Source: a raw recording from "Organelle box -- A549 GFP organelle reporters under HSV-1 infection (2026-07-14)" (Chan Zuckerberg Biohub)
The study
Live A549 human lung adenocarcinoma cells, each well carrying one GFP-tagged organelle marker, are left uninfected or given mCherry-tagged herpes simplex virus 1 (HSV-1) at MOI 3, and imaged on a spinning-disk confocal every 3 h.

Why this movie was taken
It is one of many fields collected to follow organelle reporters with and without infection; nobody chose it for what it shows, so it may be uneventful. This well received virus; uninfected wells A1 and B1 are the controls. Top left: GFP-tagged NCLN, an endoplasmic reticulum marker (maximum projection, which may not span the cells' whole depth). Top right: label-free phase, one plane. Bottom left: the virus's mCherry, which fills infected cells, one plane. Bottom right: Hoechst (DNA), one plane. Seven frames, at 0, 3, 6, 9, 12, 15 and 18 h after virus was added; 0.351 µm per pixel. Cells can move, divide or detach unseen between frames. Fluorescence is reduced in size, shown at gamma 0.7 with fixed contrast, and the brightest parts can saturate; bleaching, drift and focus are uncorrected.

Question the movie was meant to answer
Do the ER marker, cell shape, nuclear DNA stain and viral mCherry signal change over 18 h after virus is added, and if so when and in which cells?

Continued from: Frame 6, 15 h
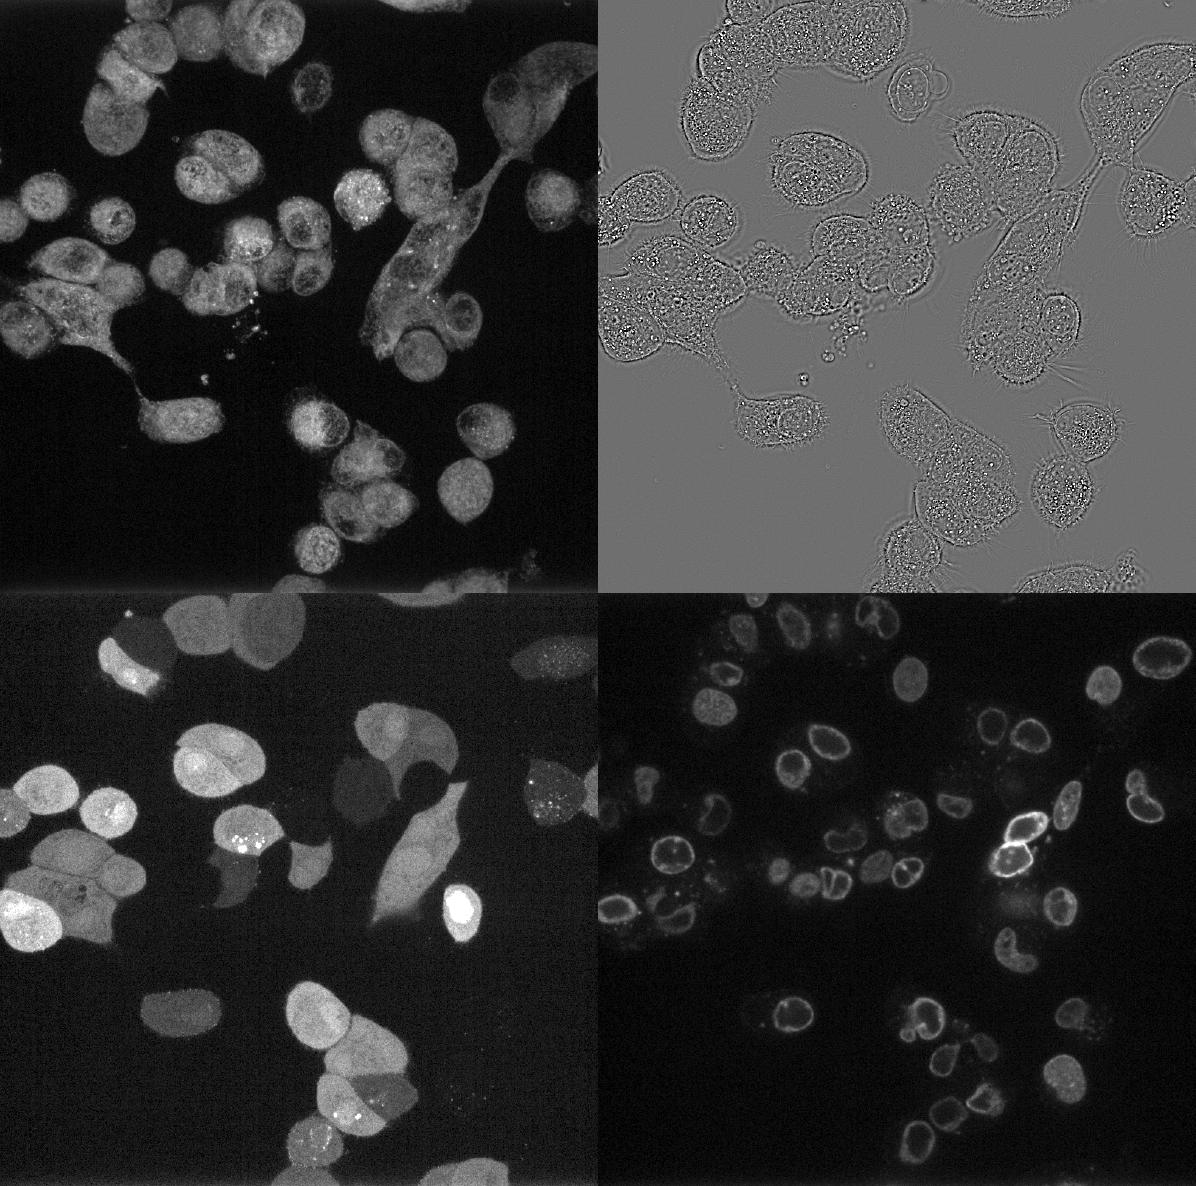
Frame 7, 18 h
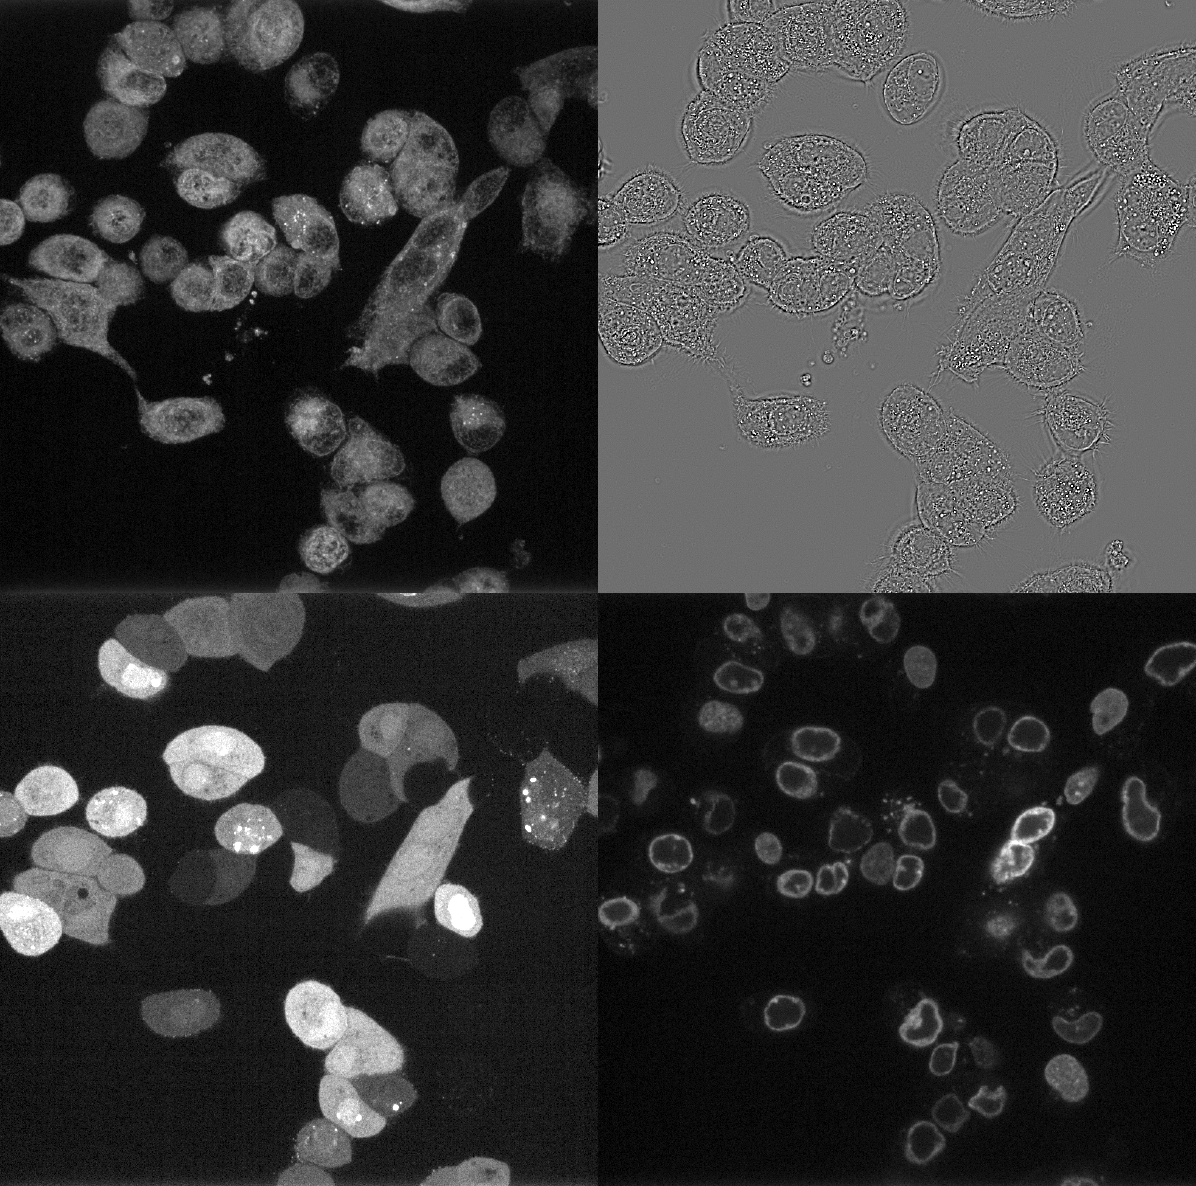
Infection is still recruiting late cells while established ones deepen. Three new dim mCherry-positive cells, two in the central cluster and one below the small intense cell, adjoin earlier positives. In the central two, nuclei filled with Hoechst at 15 h become rimmed, again linking viral expression to chromatin displacement. The upper-left pair brightens further, especially over its nuclei, and the late partner has now drawn level in its cytoplasm. A few rounded or tapered cells remain mCherry-negative, several with filled nuclei, so rounding alone does not identify infection.

In the lower right-edge cell, puncta swell into blobs far larger than single virions, favouring vesicles or aggregates; finer dots outside it could be virus or membrane fragments.

The cell near the top stops blebbing and becomes a smooth oval, yet keeps patchy NCLN and a filled nucleus, so it is injured but not evidently emptied. The central unit's bridge toward the upper-right cells breaks as those cells contract. NCLN persists to 18 h with local puncta and vacuole-like gaps, so the ER reorganizes in places without evident wholesale loss. The cells' total spread area has stopped shrinking, at about a third of the field.

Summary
HSV-1 takes over these A549 cells asynchronously: it expresses its genes in the nucleus, pushes host chromatin aside, and the treated cells lose spread area. At 0 h they form a spread island with reticular NCLN, mostly filled nuclei and no viral mCherry. By 3 h many edge cells have contracted, while mCherry is at most barely detectable in two. By 6 h about ten cells clearly express it, several with Hoechst reduced to a nuclear rim, which fits replication compartments pushing chromatin outward, as reported elsewhere (PMC6832731). Positive cells reach about twenty at 9 h and thirty at 12 h, including island interior cells. From 15 to 18 h a few late cells join while many established ones brighten, often over their nuclei. NCLN-covered area halves, from 66% to 32% of the field; most cells end compact but attached, though one compact cell probably broke up by 6 h. In three uninfected fields area and nuclear number grow, with mitoses seen in two. Late onset could reflect slow primary infection or spread of progeny virus; the movie cannot separate these.

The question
Largely answered, with uninfected wells for comparison. Viral mCherry is absent at 0 h, unmistakable at 6 h, then wider and brighter through 18 h; it never appears in uninfected wells. Nuclear DNA changes from filled to rimmed in many positive cells from 6 h: the median edge-to-centre Hoechst ratio rises from 0.95 to 1.55, without a comparable rise in uninfected fields. The elongated central unit between 9 and 12 h is the best case. Hoechst also dims faster than in uninfected cells, though focus contributes. Shape changes from 3 h, before most mCherry and in negative cells too; uninfected cells spread instead, so contraction goes with virus treatment. NCLN is redistributed as cells compact, but specific ER remodelling is not established. Its median brightness falls about 46%, against 18 to 31% in uninfected fields, so bleaching may explain part; reduced synthesis or cell height beyond the projection could explain the rest.

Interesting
1. The tethered lower-left cell was among the first positives, with a rimmed nucleus at 6 h, yet its mCherry plateaus from 9 h while later cells overtake it. Infection may have stalled, or protein synthesis may have shut down. The plateau is clear, the cause is not. Test with more frequent imaging, a death dye and staining for early and late viral proteins.

2. A faintly positive cell sits inside a neighbour's vacuole at 6 h; by 9 h the vacuole is gone and a strongly positive cell lies beside a barely positive one. That partner, probably the host, then catches up: a third of the mCherry at 12 h, equal at 18 h, its nucleus hollowing on the way. Enclosure is clear, escape probable, transfer of virus only possible. Five-minute 3D imaging with membrane labels, with and without a ROCK inhibitor, would test it.

3. Contraction often precedes detectable mCherry, and appears by 3 h in three virus-treated fields but in none of three uninfected ones. It could be an entry or early viral effect, a response to neighbours, or a component of the inoculum. Compare mock-treated, UV-inactivated and live virus, staining for ICP4.

